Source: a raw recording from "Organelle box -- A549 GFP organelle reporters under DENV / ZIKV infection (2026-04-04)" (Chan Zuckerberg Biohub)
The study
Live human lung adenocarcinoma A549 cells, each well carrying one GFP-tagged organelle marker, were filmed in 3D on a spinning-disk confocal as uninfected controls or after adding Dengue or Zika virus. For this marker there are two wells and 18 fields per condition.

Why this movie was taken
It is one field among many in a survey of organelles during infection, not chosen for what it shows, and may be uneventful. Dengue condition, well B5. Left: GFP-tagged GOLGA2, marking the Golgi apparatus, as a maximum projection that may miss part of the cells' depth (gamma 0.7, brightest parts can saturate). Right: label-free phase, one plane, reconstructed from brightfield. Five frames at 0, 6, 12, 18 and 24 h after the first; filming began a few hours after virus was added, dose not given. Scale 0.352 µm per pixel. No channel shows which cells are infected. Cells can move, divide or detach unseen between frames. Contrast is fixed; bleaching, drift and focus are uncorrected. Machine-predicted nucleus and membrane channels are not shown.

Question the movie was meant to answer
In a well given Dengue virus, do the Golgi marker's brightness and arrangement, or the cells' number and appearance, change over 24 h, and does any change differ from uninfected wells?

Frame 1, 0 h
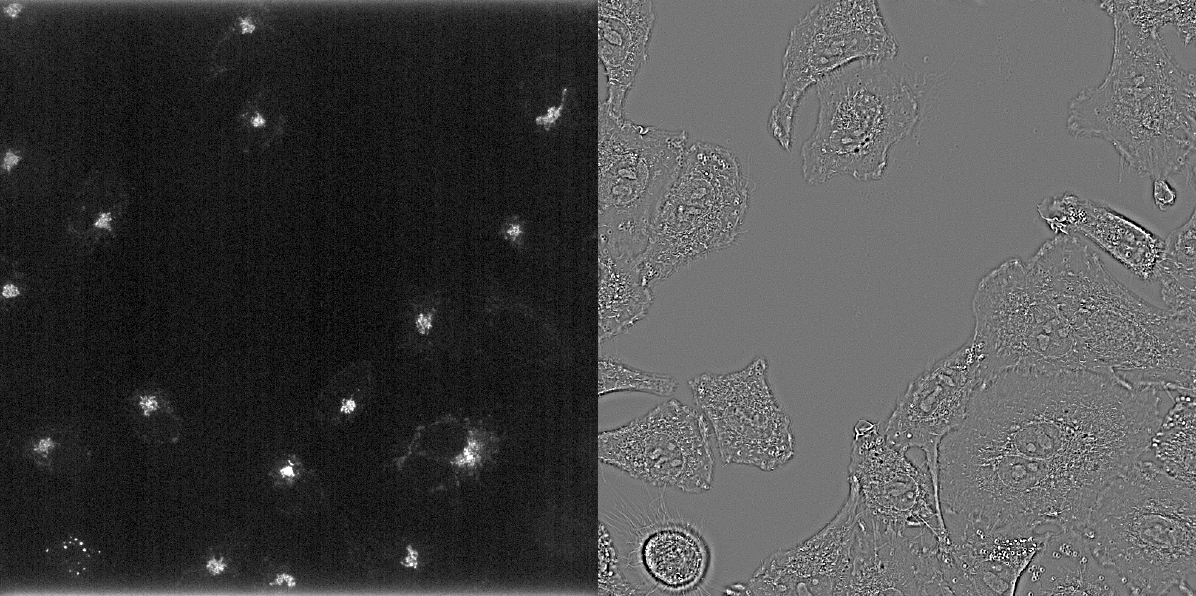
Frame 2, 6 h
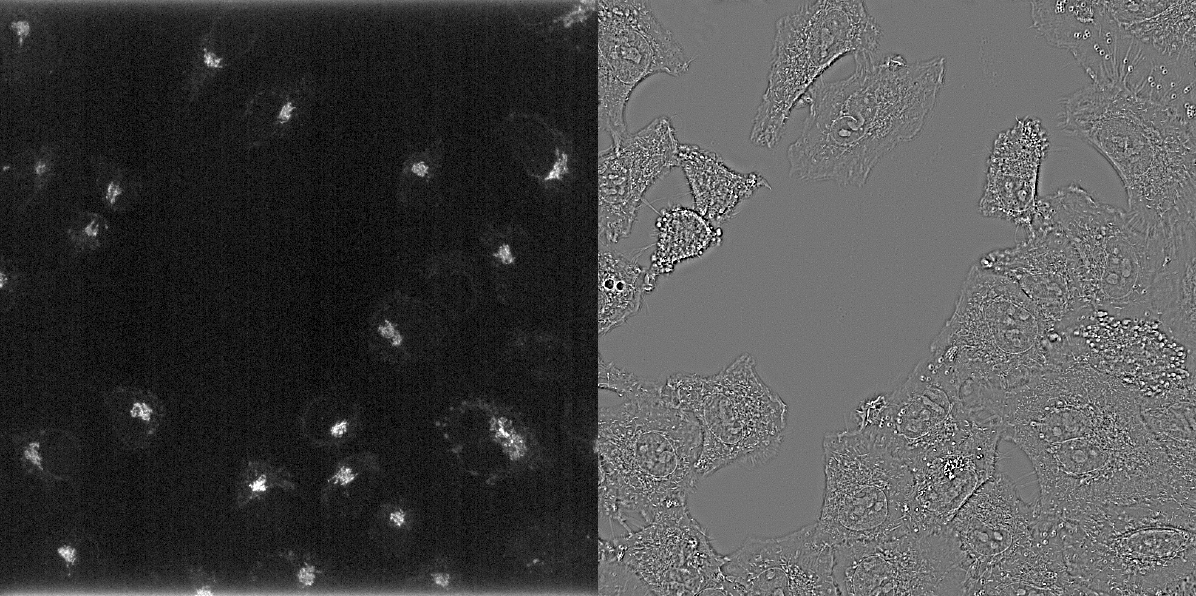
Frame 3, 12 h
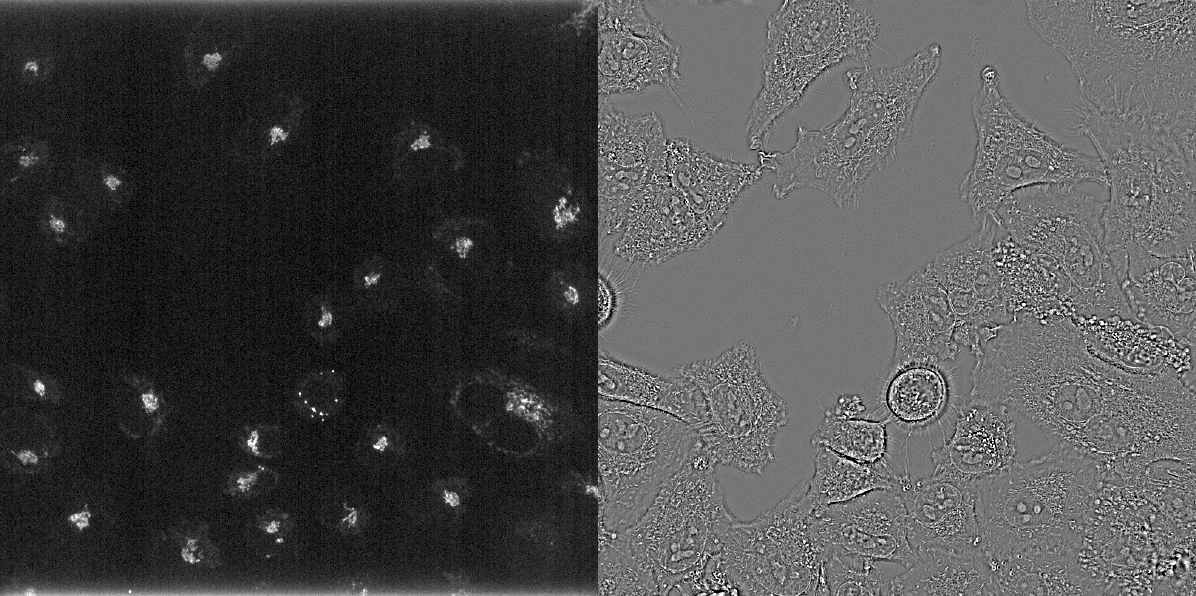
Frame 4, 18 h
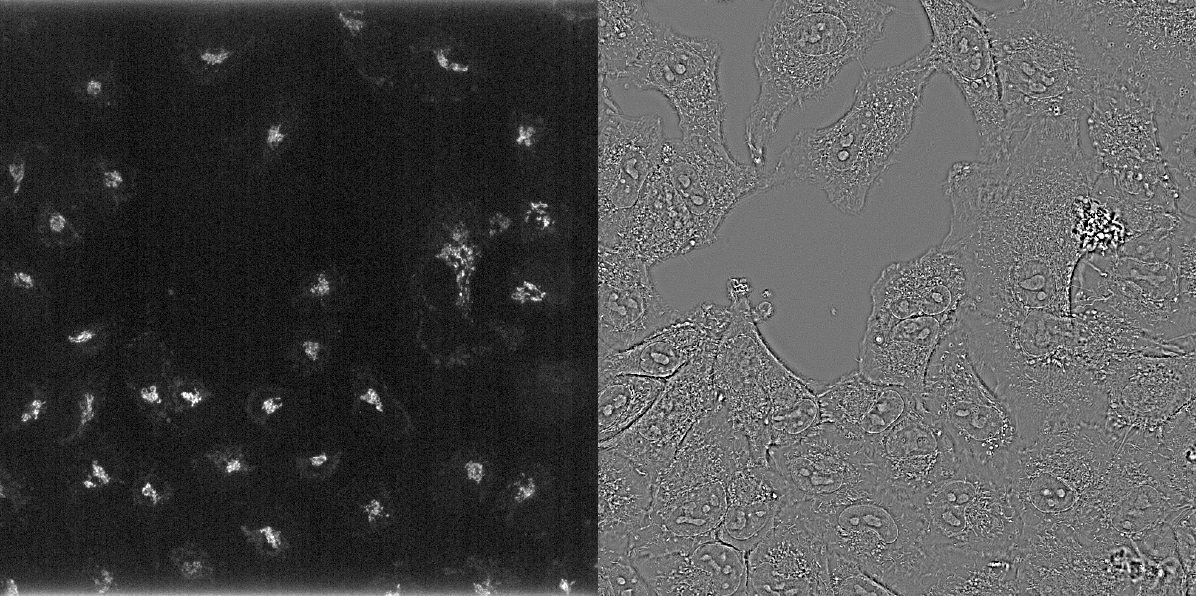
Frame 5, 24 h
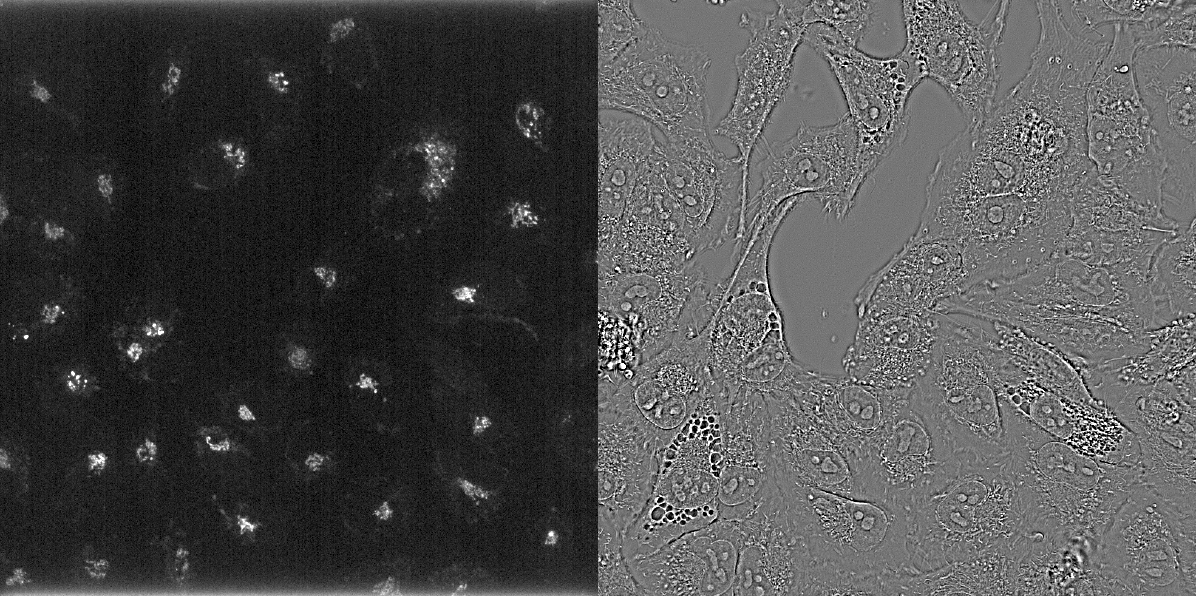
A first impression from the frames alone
The cis-Golgi becomes beaded late and field-wide while staying beside the nucleus. Seen: GOLGA2 is one or two joined pieces in most cells through 12 h. Three or more bright pieces appear in about 43% of ordinary Golgi at 18 h and 55% at 24 h, with no general dispersal. Earlier scoring of companion fields gave 55-57% in three Dengue fields against 11-17% in three uninfected fields at 24 h, with overlap at 0 h. Known: GOLGA2 helps link stacks into a ribbon, and the juxtanuclear position depends on microtubules and dynein. Inference: links between stacks weaken while anchoring near the centrosome persists, which differs from a microtubule-loss type of scattering. Secretory load, stress signalling, cell-cycle stage or crowding could do this, and no signal identifies infected cells.

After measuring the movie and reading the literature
Golgi beading rises late in two Dengue fields
At 24 h of filming, 18 of 52 measured cells in two Dengue-treated fields had a Golgi (the cell's protein-sorting organelle) broken into several beads within one small patch, against 9 of 100 in three uninfected fields, and one Zika-treated field had 6 of 23.

What cannot be tested comes first: nothing marks infected cells, Golgi ribbon continuity, the centrosome or a viral compartment. The cause and mechanism are therefore inferred.

What is seen is a late change in Golgi shape. In the main Dengue field, Golgi with three or more peaks were 1/11, 0/13 and 2/20 at 0-12 h, then 8/29 and 8/24 at 18 and 24 h. A field from the second Dengue well reached 10/28. Together Dengue gave 18/52 at 24 h and uninfected fields 9/100. Unlabelled scoring of shuffled crops gave 12/44 against 3/66 strictly discontinuous Golgi, though I had already seen whole frames. One Zika field gave 6/23 by peaks and 8/22 by scoring, but was not raised at 18 h (3/26).

The Golgi remains one patch, only modestly looser: a 90% radius of 3.8-4.2 against 3.2-3.6 µm. In about 11 of 18 beaded Dengue Golgi with a clear nuclear outline, it lay beside or over the nucleus; the rest were unclear.

Crowding, division, noise, blur and brightness do not remove the difference. The maximum projection could merge or overlap pieces and hide depth, so it affects piece number and apparent hollowness; but all conditions were projected alike, and it is unlikely to create a late group difference. The frames are six hours apart and cells were not followed. Only two Dengue wells were sampled, so field-level significance is limited.

Some measurements speak against a simple account. Uninfected well B1 had 3/12 and 4/16 beaded early. Dengue fields had higher fine contrast at 0 h, without more peaks. A first threshold count separated groups poorly. Phase texture did not predict beading in Dengue cells.

The proposal that links weaken while anchoring persists is untested. A dim centre appears in 19/52 Dengue Golgi and 7/100 uninfected, which would fit stacks displaced around a viral compartment. However, fragmentation itself can dim the centre, and angular coverage was lower in virus fields, so a general ring is not shown.

No paper accompanies the data. The nearest known result that I opened reports GM130 reorganising around the Zika viroplasm in SNB19 cells. Another reports diffuse GM130 at 48 h with Dengue or Zika. What remains new is the count and timing of compact beading in live A549 cells in Dengue wells: a new case of a known kind. Staining for viral protein and a centrosome marker would decide the mechanism.

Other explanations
The first three are mechanisms, given that the change is virus-associated; their percentages are rough judgements.

1. Stacks rearranged around a juxtanuclear viral compartment, about 40%. For: dim centre in 19/52 Dengue against 7/100 uninfected; also in Dengue Golgi with 2 or fewer peaks (AUC 0.26); reported for Zika. Against: fragmentation alone can lower centre brightness; overall angular coverage around the centre is lower, not higher, in Dengue (AUC 0.39) and Zika (0.35), so a general ring is not shown; Zika hollowness is weak (p=0.05; AUC 0.44, p=0.41 in Golgi with few peaks).

2. Ribbon unlinking through secretory or Golgi stress, about 35%. For: Golgi stress reported with both viruses. Against: that report shows diffuse cytoplasmic GM130.

3. General cytopathic stress, about 25%. For: strong phase texture covers 9-14% of virus fields against 4-6% of uninfected; beading follows it in Zika (rho 0.53, n=23). Against: beading also in low-texture Dengue cells, 26% of 19 against 5% of 66 uninfected.

Non-virus rivals for the difference itself:
4. Well, batch or starting-state difference, about 20%. For: 0 h contrast difference, few wells. Against: no Dengue difference in peaks at 0-12 h.
5. Division, under 5% as the main cause. Two of three strict uninfected cases are a rounded doublet, but removing close pairs leaves 40 and 35% in Dengue against 6, 0 and 14%.
6. Crowding, under 5%: uninfected fields are denser, and at 2-4 neighbours the means are 2.53 (n=34) and 1.34 (n=47).
7. Focus, projection or signal, about 5%: see blur, noise and dimming tests. Projection depth cannot be tested.

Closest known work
Nearest opened: PMC8699624. Zika in SNB19 cells at 24 h: GM130 Golgi changes from one contiguous unit to a more dispersed structure at the core or surface of a viroplasm organised around the centrosome. Same: cis-Golgi marker, late change, association with a central structure. Differs: Zika only, glioma cells, fixed, viral co-stain. The caption of Figure 3g' suggests that it shows this.

PMC8648732 (opened): Dengue and Zika in Vero, BHK-21 and C6/36 at 48 h; GM130 becomes fuzzy through the cytoplasm. Same viruses and marker; differs in diffuse pattern, time, cells, and lack of a bead count.

PMC13288479 (opened with search words only; a check returned only the reference list): its abstract reports asymmetric clustering of Zika and West Nile vesicles in A549.

PMC10754076 (opened): perinuclear flavivirus replication compartments; the returned passage has no Golgi measurement.

PMC7925091 (not opened, abstract): hepatitis C fragments the Golgi.

Left as new: counts and timing of compact cis-Golgi beading in live A549 cells in Dengue wells.

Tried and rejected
A count of pieces above 40-60% of each Golgi's maximum separated groups poorly; it merges close beads that are visible, so peak counting and unlabelled scoring replaced it. This was a choice made after seeing the failure.

Brightness concentration in the top 20 pixels went down in Dengue (AUC 0.39) and up in Zika (0.68), so it is not a shared feature.

A ring claim was narrowed: hollow Golgi with signal in at least 10 of 12 sectors were 17/52 Dengue, 4/23 Zika and 5/100 uninfected, but 5 of 7 hollow uninfected Golgi also passed, and overall angular coverage is lower in virus fields.

Phase texture did not mark beaded Dengue cells.

A regression with brightness and contrast left 0.35 peaks for the virus group, less than the raw difference; those covariates are themselves affected by beading, so it was not decisive.

Cells were not tracked across 6 h gaps.

